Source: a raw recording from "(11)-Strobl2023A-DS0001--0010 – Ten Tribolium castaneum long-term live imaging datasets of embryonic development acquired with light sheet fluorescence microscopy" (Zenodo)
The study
The authors film untreated transgenic embryos of the red flour beetle by digitally scanned light sheet microscopy during blastoderm formation, a period of synchronous nuclear divisions. Six embryos carry a red tubulin label only; four also carry a green histone label. The collection documents normal development in these lines; there is no treatment or stimulus.

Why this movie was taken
It is one of the single-label recordings. It shows one living, dechorionated embryo, Ub alpha-tubulin-mRuby2 line #2 (homozygous, as inferred from the paper). Grey is mRuby2-tagged alpha-tubulin, in microtubules and as free tubulin; nuclei and membranes are not labelled separately. Each frame is a z maximum projection from one direction, so depth is lost and the far side is not seen. The long axis is vertical; which end is anterior and which side faces the camera are unknown. There are 41 frames, 6 min apart, from 0 to 240 min, so faster events fall between frames. Recording starts about 15-16 h after egg laying (mostly at 20 C). Scale about 1.29 µm per pixel. The preview was intensity-adjusted, possibly per time point, so brightness is not quantitative. The right side is dimmer, probably from one-sided illumination. The time stamp and scale bar were blacked out.

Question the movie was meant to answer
How does the tubulin pattern at the embryo surface change over time during blastoderm formation, and is its timing the same across the embryo?

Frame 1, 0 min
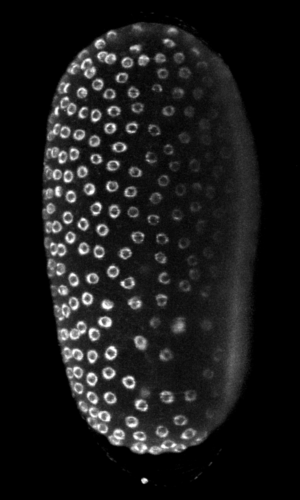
The embryo is a syncytium at this stage: its nuclei divide in shared cytoplasm without being separated into complete cells. Each nucleus, with its surrounding cytoplasm and microtubules, forms an energid. In *Tribolium*, early nuclei multiply within the yolk, move to the periphery and divide there in near-synchronous waves before membranes enclose them as blastoderm cells. Microtubules help position and space the energids, then reorganise into the spindles that separate chromosomes. Tagged alpha-tubulin should therefore report the cycle through the switch between perinuclear arrays and spindles, and the movie tests whether that switch happens everywhere at once.

Energids have already reached the surface, but they are still widely spaced. Nearly all carry a tubulin ring around a dark centre, which means the nuclei exclude tubulin and their envelopes are probably intact. This fits interphase or early prophase. Many rings are thicker on opposite sides, perhaps at separated centrosomes preparing for division, although I cannot resolve them. No clear spindles are visible, so the field looks broadly in phase. Toward one pole, on the face toward us, energids are sparser and several are blurred, probably because they lie deeper and are still arriving. The dim flank is poorly lit, so its timing is harder to judge.

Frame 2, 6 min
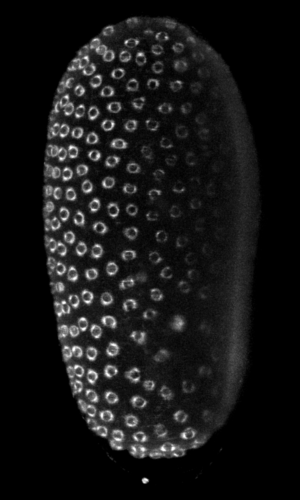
The energids are still between divisions, but their microtubules look more polarised, as expected of nuclei preparing for mitosis. Tubulin remains excluded from nearly every nucleus, so most envelopes are probably still intact. Many rings are now thinner along their sides, with tubulin concentrated in two opposite caps. That fits nucleation from separated centrosomes in late interphase or prophase, although the centrosomes themselves are not resolved. No clear spindles or paired daughters have appeared, and the well-lit flank and both poles still look broadly in phase.

The sparse region supports the idea of late arrival. At least two energids that were blurred patches have become defined rings, probably because they rose to the surface without dividing. Another faint patch nearby has brightened, while one large blurred patch remains and a neighbouring ring has lost definition, so movement is not uniformly outward. These energids also shift relative to one another, probably as cytoplasmic flow or microtubule-based spacing redistributes them.

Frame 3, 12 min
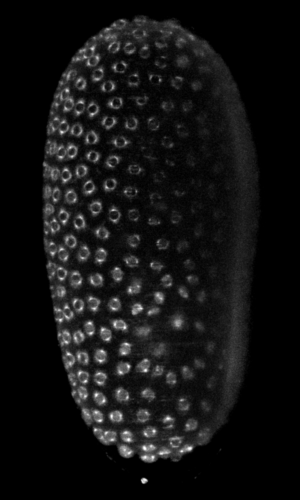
Mitosis is starting, and it starts toward the sparse pole. There, most energids have lost the dark centre: tubulin now fills the nuclear area between two compact bright spots. Nuclear envelopes have probably become permeable or broken down, letting free tubulin in while the centrosomes, now acting as spindle poles, nucleate more microtubules. This fits prometaphase with early spindle assembly; I see no convincing separated daughters yet.

Toward the opposite pole, nuclei still exclude tubulin inside capped rings, with intermediate forms between. So the "broadly in phase" reading holds only coarsely: within 6 min a phase difference has emerged along the long axis. It resembles the mitotic waves of other insect syncytia, where Cdk1 activity spreads through shared cytoplasm, but one frame cannot show that a front is moving.

The sparse region is also filling from the side. Energids from the well-lit flank slide into it by about 10 µm in 6 min, and those at mid-embryo drift the same way by about 6 µm, while the brightest deep patch stays put. The surface layer is therefore flowing over deeper, slower material, probably moved by the cortex or cytoplasm. One defined ring there has become a blurred patch, probably by sinking or tilting, so energids there are not simply rising.

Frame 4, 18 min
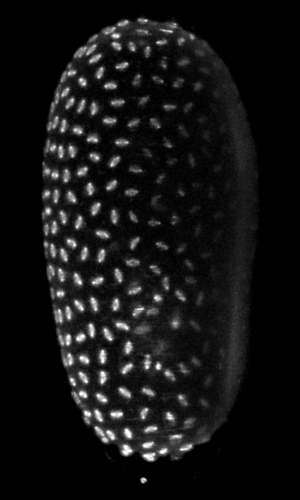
Nearly every energid is now in mitosis: the rings have been replaced by compact bipolar spindles right along the embryo, including the end that still had dark-centred nuclei at 12 min. Envelope permeabilisation and spindle assembly there took no more than 6 min, so the lagging end has largely caught up. Each spindle is about as long as the former ring but much narrower, with tubulin drawn in from the perinuclear array and the cytoplasm, as expected when Cdk1 makes microtubules short and dynamic.

Most look like metaphase spindles, with bright poles and no clearly separated daughters. Early anaphase is possible, because chromosomes are unlabelled, so a small remaining phase difference could be hidden.

Most spindles lie roughly parallel to the surface, which would keep both daughters in the peripheral layer, but their in-plane directions vary among neighbours. In the sparse region, one blurred patch has become elongated, suggesting a deeper energid also has a spindle; another remains too faint to stage.

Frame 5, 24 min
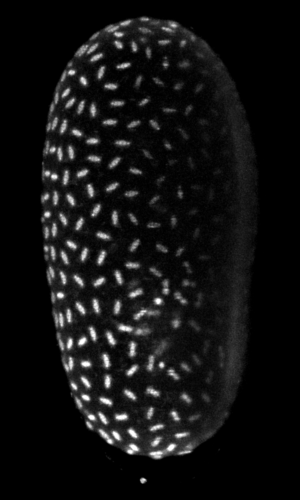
The energids remain in mitosis, and their spindles have matured from compact, pole-heavy spindles into slimmer, slightly longer rods with more even tubulin along their length. This fits late metaphase or early anaphase, as microtubules are rearranged between the poles. Faint banding crosses some rods, but without a chromosome label I cannot tell whether chromatids have separated. No paired daughters are evident, and both ends now look alike, so the early lead has shrunk below what 6 min sampling resolves.

Most spindles keep their orientation, so each division axis was largely set by 18 min. A few compact round spots in the sparse region are probably spindles seen end-on, which could send one daughter inward. The deep patch too faint to stage at 18 min is now an elongated bar, suggesting that deeper energids share the same cycle.

The scalloped surface at the pole near the sparse region has smoothed, perhaps as cortical bulges over the energids relax during mitosis.

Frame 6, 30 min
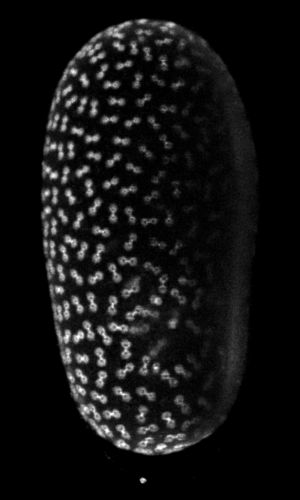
The energids have passed through anaphase into telophase across the embryo. Nearly every rod has become a dumbbell: two tubulin rings around small dark centres, joined by a bright bridge. The centres are probably daughter nuclei excluding tubulin again as envelopes reform. Falling Cdk1 activity would allow this and let microtubules regrow around them, while the bridge is probably the compacted central spindle. In a syncytium, this bridge need not mean that cytoplasm is being cut.

Most dumbbells keep the axes of their earlier rods but are longer, so the spindle elongated along a set direction and pushed the daughters apart. Both ends have reached this stage, although daughters near the sparse pole look slightly larger and more open, perhaps a remnant of its early lead. In the half around the sparse region, whole dumbbells also slide together by up to about 10 µm, back toward the well-lit flank. Because sisters and neighbours move as a sheet, this is surface flow and not spindle elongation.

There, one spot seen as round at 24 min now shows a ring overlapping a bright centre, supporting an end-on or tilted division. Deeper energids remain blurred bars; whether they lag or are simply unresolved is unclear.

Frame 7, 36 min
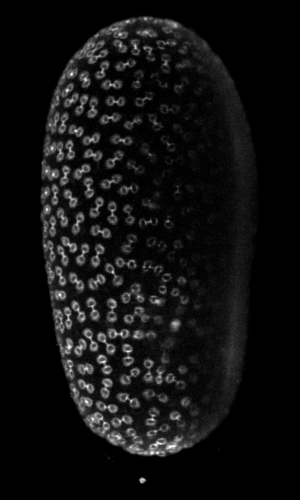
The daughter energids are leaving mitosis: their nuclei are growing while the link between sisters is dismantled. Tubulin now forms thinner, wider rings around larger dark centres, as expected if reformed envelopes are importing material and nuclei are swelling while microtubules rebuild around them. Most bridges have narrowed to threads, often brightest near the middle, and some are gone, so central-spindle microtubules are probably being compacted and lost. Sisters mostly keep their division axis and have moved slightly apart. Many daughters are still flattened across that axis, probably because they have not yet rounded up after anaphase.

Both ends look alike, with bridged pairs in each, so no clear phase lead remains. The surface flow around the sparse region reverses: energids there now travel up to about 14 µm away from the well-lit flank and toward the sparse pole, while those in the opposite half hardly move. The cortex or cytoplasm therefore shifts back and forth during this mitosis.

In the sparse region, one deep bar has resolved into two separate patches, evidence that this energid divided nearly in step with the surface. Another has faded and spread, probably as its spindle disassembled or its daughters sank. The ring overlapping a bright centre is now a close pair, confirming a tilted division whose daughters both lie near the surface.

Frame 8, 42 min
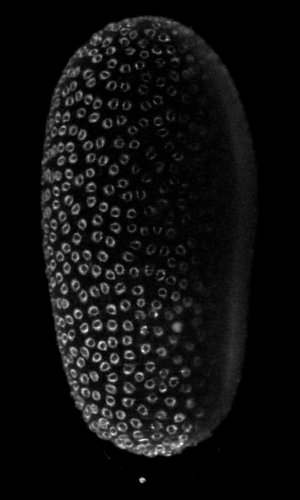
The daughter energids have returned to interphase as separate, more evenly spaced units. The threads between sisters have almost all gone, so the remaining central-spindle microtubules were dismantled within about 6 min. Tubulin again surrounds larger, clearer dark centres, consistent with nuclei still swelling behind intact envelopes. Most rings have lost their flattened shape, and many sisters have moved apart until they are hard to pair by distance alone. Repulsion between neighbouring microtubule arrays probably drives this spacing. One round of division has thus packed the surface more densely.

On top of it, most of the surface layer flows toward the sparse pole, by about 10 µm in 6 min at mid-embryo and beyond, while the embryo's outline barely changes. This coherent movement brings energids toward the formerly sparse face, so flow as well as division is evening out their density.

Many rings are thicker on one side, perhaps where a single or newly duplicated centrosome nucleates microtubules; two-capped rings are less common than before mitosis. Both ends match within 6 min sampling. In the sparse region, a compact bright spot beside a faint ring may be a bridge remnant seen end-on after a tilted division. Some blurred patches persist, so a few energids probably still lie deeper.

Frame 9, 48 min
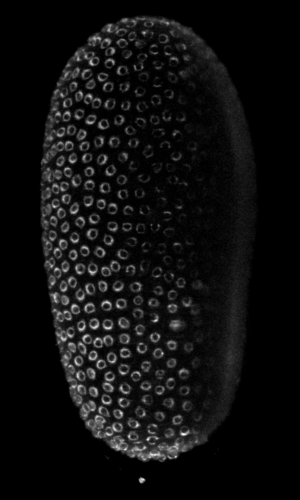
The energids are settling into interphase, with no sign of another division yet. Their nuclei still exclude tubulin, and most perinuclear rings are rounder, with wider dark centres and more even walls, consistent with nuclei still swelling as microtubules spread around them. Neighbours keep their relative positions, so most sister separation was over by 42 min and only finer spacing adjustments continue. Many rings keep one brighter arc, and paired opposite caps remain uncommon, so preparation for the next spindle is probably not far advanced. Both ends look alike.

In the sparse region, at least two blurred patches have become defined rings without dividing, so energids are probably still rising there, now in the interphase after this mitosis. The brightest deep patch has broadened and become streaky, perhaps through unresolved microtubule rearrangement or tilting. The compact spot I called a possible bridge remnant now appears to be a bright crescent on a partial ring, so it was more likely a dense microtubule array on one energid.

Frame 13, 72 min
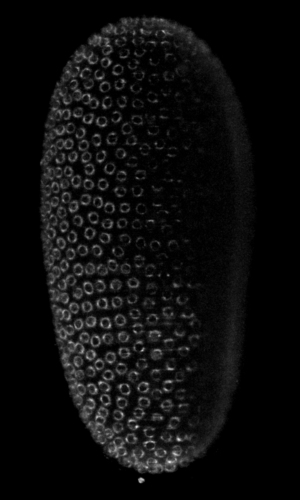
The energids spend these 24 minutes in interphase and do not divide again. Nearly all nuclei still exclude tubulin, and no spindles or new sister pairs appear. The perinuclear rings widen by about a tenth in radius, consistent with slow nuclear swelling and probably DNA replication, which this label cannot show. Microtubules remain in perinuclear arrays at both ends, so no phase lead is detectable. On the poorly lit side, many rings keep only two arcs facing the same way; this shared direction suggests uneven illumination, not separated centrosomes.

The slow change is mechanical: the sparse pole bulges outward by roughly 15 µm, fastest at first, while the other pole stays put. Energids near it move outward and keep their neighbours, so the syncytial surface is probably spreading as the cortex or yolk relaxes. The surface flow that accompanied the division has stopped elsewhere.

The bright deep patch dissolves into faint streaks by about 60 min, probably by sinking or microtubule dispersal. A few nearby rings have tubulin over their centres, but as isolated cases they more likely reflect tilt or depth than early mitosis.

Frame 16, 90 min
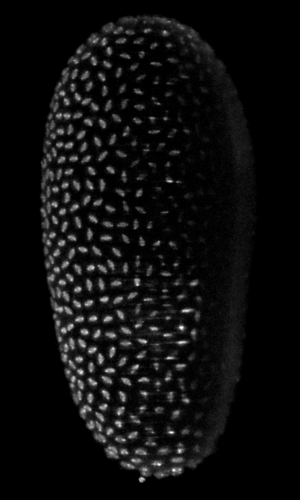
The energids have entered a second round of mitosis, about 72 min after the first. At 78 min nearly all nuclei still exclude tubulin, so their envelopes are probably intact. By 84 min a broad belt between mid-embryo and one pole leads: tubulin fills its nuclei, with two bright spots in many, consistent with permeabilised envelopes and centrosomes becoming spindle poles. Some spots are not yet opposite each other, so bipolarity is still being established. Energids at both poles keep dark-centred rings then, with intermediates between.

By 90 min compact, mostly metaphase-like spindles extend from pole to pole, so the late ends caught up within 6 min. This graded order fits Cdk1 activity spreading from the belt through shared cytoplasm, or a regional timing difference without a travelling signal. Neighbouring spindles again point in varied directions; on the dim side, streaks along the light path make orientation unreliable. No separated daughters are evident.

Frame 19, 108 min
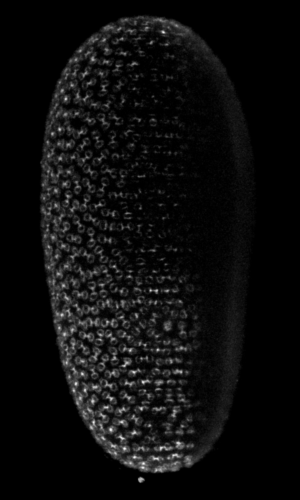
The energids complete their second division, and the belt that entered mitosis first also leaves it first. At 96 min many belt spindles are two-lobed with a paler waist, fitting anaphase as microtubules reorganise between separating chromatids, while many near both poles are still plain rods. By 102 min tubulin-excluding daughters joined by bridges lie along the embryo, so envelopes are probably reforming as Cdk1 activity falls. By 108 min nuclei have swollen; many belt sisters have lost their bridges, whereas more pairs toward the poles keep them. Timing is therefore regional throughout this mitosis, within roughly one frame. Envelope permeabilisation to daughter rings again took about 18 min, so mitosis has not detectably slowed.

Sisters mostly keep their spindle axes and crowd the surface further. In the belt, one compact spot becomes a broad patch without a clear dark centre, probably an end-on division with overlapping daughters.

The surface is scalloped during this metaphase and smooths only afterward, which weakens my idea at 24 min that mitosis itself relaxes the bulges.

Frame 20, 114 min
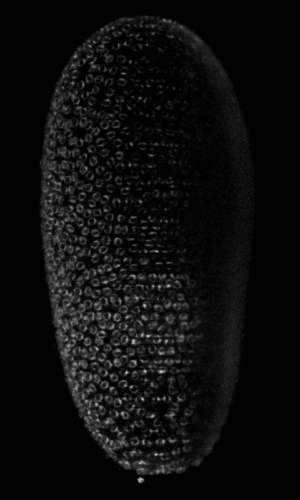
The energids return to interphase after their second division: most nuclei sit in separate, rounder tubulin rings, and most bridges between sisters have been dismantled. The last clear bridges lie mainly near the pole closest to the early belt, so that pole lags by up to about one frame, and the phase difference seen at mitotic entry survives into exit. The crowded energids exclude tubulin from their nuclei, as expected with envelopes intact, and many rings keep one brighter arc, perhaps around a centrosome.

The surface layer also converges on mid-embryo. Energids in both halves travel toward it by roughly 12 µm in 6 min, keeping their neighbours, while those at mid-embryo hardly move along the axis and both poles stay put. A dark gap about one energid wide on the well-lit flank rides along with its neighbours. This is therefore surface flow beneath a fixed outline, not sister separation or drift of the whole embryo. In *Drosophila*, cortical contractions toward mid-embryo drive cytoplasmic flows in earlier nuclear cycles (PMC10645513); something similar, or yolk movement, could act here, but actin and myosin are unlabelled. As flow also accompanied the first mitosis, it may be coupled to the division cycle.

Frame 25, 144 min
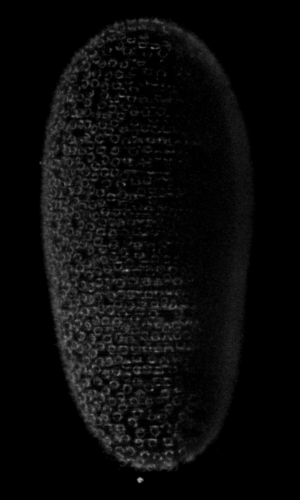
The energids remain in interphase through these 30 minutes. Their nuclei still exclude tubulin, and no spindles or new sister pairs appear at either end. Unlike in the previous interphase, the perinuclear rings do not detectably widen: their radius stays near 4.6 µm, smaller than before, so crowded nuclei may have little further swelling to do. The rings also stand out less from a growing haze between them, perhaps because microtubules or free tubulin spread into the cytoplasm; bleaching or intensity adjustment could also lower this contrast. It is now about 42 minutes since daughter rings appeared, and the previous interphase lasted longer than that, so the cycle has not demonstrably slowed.

The surface flow toward mid-embryo does not continue at its earlier pace; only a slow drift of a few micrometres per frame remains, mainly in the half nearest the early belt's pole, and neighbours largely keep their places. The fast movement was therefore a pulse around mitotic exit. That pole retracts by about 6 µm and the other by 2-3 µm, perhaps through cortical tension or yolk redistribution.

In the early belt, a blurred patch fades by about 132 min and leaves a dark gap, probably because an energid, or overlapping daughters, sank from the surface.

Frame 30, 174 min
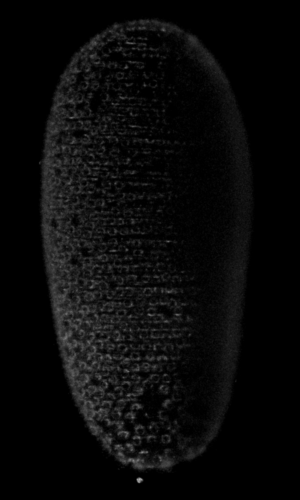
The energids stay in interphase, and this cycle is now clearly longer than the last: daughter rings appeared by 102 min, so 72 min have passed without spindles or sister pairs, compared with about 54 min from daughter rings to envelope permeabilisation before. In other insect syncytia, cycles lengthen as nuclei become denser and zygotic transcription rises, which may apply here. Most nuclei still exclude tubulin, but their rings fade further into the haze, through microtubule redistribution or bleaching.

The main change is local. Near one pole, where energids are more widely spaced, a gap opens by 150 min and grows to roughly 60 µm by 174 min. Several rings there blur or vanish without forming spindles, while most neighbours keep their places, so those energids probably sank or the surface dimpled; sideways displacement may contribute. Some rings at its edge become crescents, fitting tilt or asymmetric microtubule arrays. *Drosophila* embryos discard defective nuclei inward, but no defect is visible here. Smaller gaps persist elsewhere.

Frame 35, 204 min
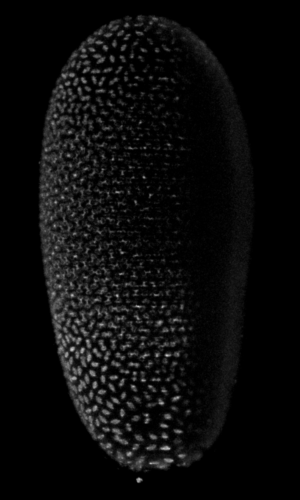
The energids enter a third mitosis, now as a visible wave. At 180 min they are still in interphase, so about 100 min separate the second and third entries in the leading region, against 72 before. By 186 min a broad mid-embryo belt already has compact spindles, while nuclei toward both poles and along the well-lit flank lag. The front advances roughly an eighth to a sixth of the embryo's length per 6 min, reaching one pole by about 198 min and the other, near the gap, by 204 min. Exit follows the same order: belt energids are now bridged telophase pairs while both poles keep spindles. Cdk1 spreading through shared cytoplasm could explain this, as could graded local timing. Mitosis still takes about 18 min locally.

As the front passes, the haze clears while spindles brighten beside hazy interphase areas, suggesting that cytoplasmic tubulin was recruited and bleaching was not the main cause of the haze.

Several spindles now occupy the gap, so some missing energids probably sank only temporarily, or neighbours moved in.

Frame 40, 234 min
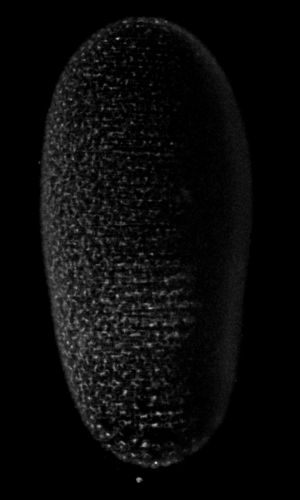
The energids complete their third division as the exit wave runs from the mid-embryo belt to the poles. At 210 min plump or two-lobed spindles remain toward both poles. By 216 min they persist mainly around the pole near the gap, and by 222 min tubulin-excluding daughters appear there too. That pole trails the belt by about three frames, much as at entry, so the delay is carried through mitosis, as expected if each energid runs a fixed programme once triggered.

Surface flow returns with exit. In the half nearest the late pole, energids travel toward mid-embryo at about 10 µm per frame, more than 20 µm in all between 210 and 228 min, and the last to move are those nearest that pole. The other half moves the same way only slightly. Because a rim of energids stays at the late pole, dark gaps widen behind the moving layer by 228 min, so stretching as well as sinking can empty the surface.

By 234 min the embryo is in interphase, with smaller, tightly packed nuclei. Haze is returning between them, supporting tubulin moving back into the cytoplasm. Short bright bars persist between dark centres, most clearly in the late region but also at mid-embryo, where bridges formed by 204 min. They outlast the earlier bridges, which vanished within about 12 min. They may be slowly dismantled central spindles, or places where neighbouring microtubule arrays meet; any link to forming membranes is a guess.

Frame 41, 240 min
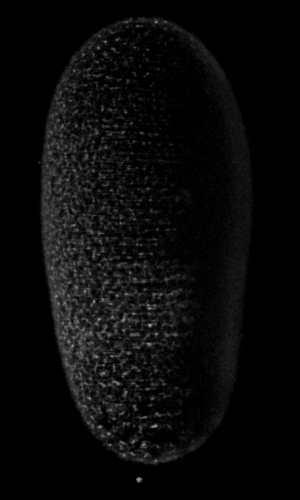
The energids remain in interphase, with no sign of a fourth division. Nuclei still exclude tubulin behind faint rings, and haze between them persists, so the early interphase arrangement is holding at both ends.

Many of the same short bars stay in place between dark centres in the late region, having now lasted about 18 min, though several are thinner or dimmer. At mid-embryo, which left mitosis about 18 min earlier, the bars have also survived long after telophase and are only now fading into the haze. Their persistence is therefore a feature of this division and not an imprint of late exit. They fit central spindles dismantled more slowly than after the first two divisions, or stable overlaps between neighbouring arrays; membrane labelling would be needed to test a role in cellularisation. The surface flow has stopped, and the gaps neither close nor visibly refill, while the late pole retracts by about 5 µm, perhaps through cortical tension.

Across the movie, tubulin thus cycles from perinuclear rings to spindles and back three times. Timing is nearly synchronous at first, then increasingly regional, with a clear mid-embryo-to-pole wave in the third division. Only the interphases lengthen measurably.

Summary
The embryo is a syncytium whose energids (nuclei with their surrounding cytoplasm and microtubules) divide at the surface. In interphase, microtubules ring nuclei that exclude tubulin (0 min). At mitosis, tubulin enters the nuclear area and forms spindles (24 min); bridged daughters then exclude it again, probably as envelopes reform. A rise and fall in Cdk1 activity would explain this switch, but it was not measured.

The first division began at 12 min and reached telophase by 30 min. The second began at 84 min, with daughters by 102 min. The third began in a mid-embryo belt by 186 min and spread to the poles by 204 min, with the last daughter rings at about 222 min. Mitosis stayed near 18 min locally, while entry-to-entry intervals in leading regions lengthened from 72 to about 100 min. Each round packed smaller energids, with shorter spindles, more densely. Each division also came with surface flow of roughly 10 µm per frame: back and forth around the sparse region in the first (6-42 min), from both halves toward mid-embryo after the second (108-114 min), and away from the late pole after the third (210-228 min). Meanwhile some blurred energids became defined at the surface and others blurred or vanished. By 240 min the energids were again in interphase.

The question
The movie answers this partly: clearly for the tubulin cycle, less fully for timing. Perinuclear rings became spindles, then bridged daughters, then rings, three times (12–42, 84–114 and 186–234 min). Timing was never perfectly uniform. At 12 min one pole led by no more than about a frame; at 84 min a broad belt led, and at 102–114 min regional exit differences remained. From 186 to 204 min a front swept from mid-embryo to both poles, and exit at 204–222 min followed the same order, with one pole about three frames late. Sampling at 6 min blurs the smaller differences. The dim flank and unseen far side cannot be judged. One embryo with unknown axes cannot establish a general pattern, and in two other recordings of this line the third division instead starts at the poles and reaches mid-embryo last.

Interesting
First, the pole that led the first mitosis appears to finish last in the third, while mid-embryo takes over. The pacemaker may move, or local nuclear density may set cycle length, as in a cricket blastoderm, where cycle length varies with local density (PMC9259616). I am confident of the third wave, less so of the reversal, because the first lead was brief. Imaging a Cdk1 sensor every 30 s from several sides, and blocking cytoplasmic continuity, would separate spread from local timing.

Second, energids blur or vanish without visible division near that late pole from 150 min, leaving gaps that only partly refill and that widen again by 228 min as the surface flows away from the pole. They may sink temporarily, be discarded or be displaced as the surface dimples; the later widening is at least partly flow. The gaps are clear, their first cause is not. Three-dimensional tracking with histone, myosin and DNA-damage markers could decide.

Third, short tubulin bars persist after the third division, for about 18 min in the late region and at least 24 min at mid-embryo, whereas bridges vanished within about 12 min after the first two. They could be slowly dismantled central spindles or array overlaps, perhaps linked to cellularisation. Their persistence is clear, their identity is not; membrane, central-spindle and microtubule plus-end markers would distinguish these.

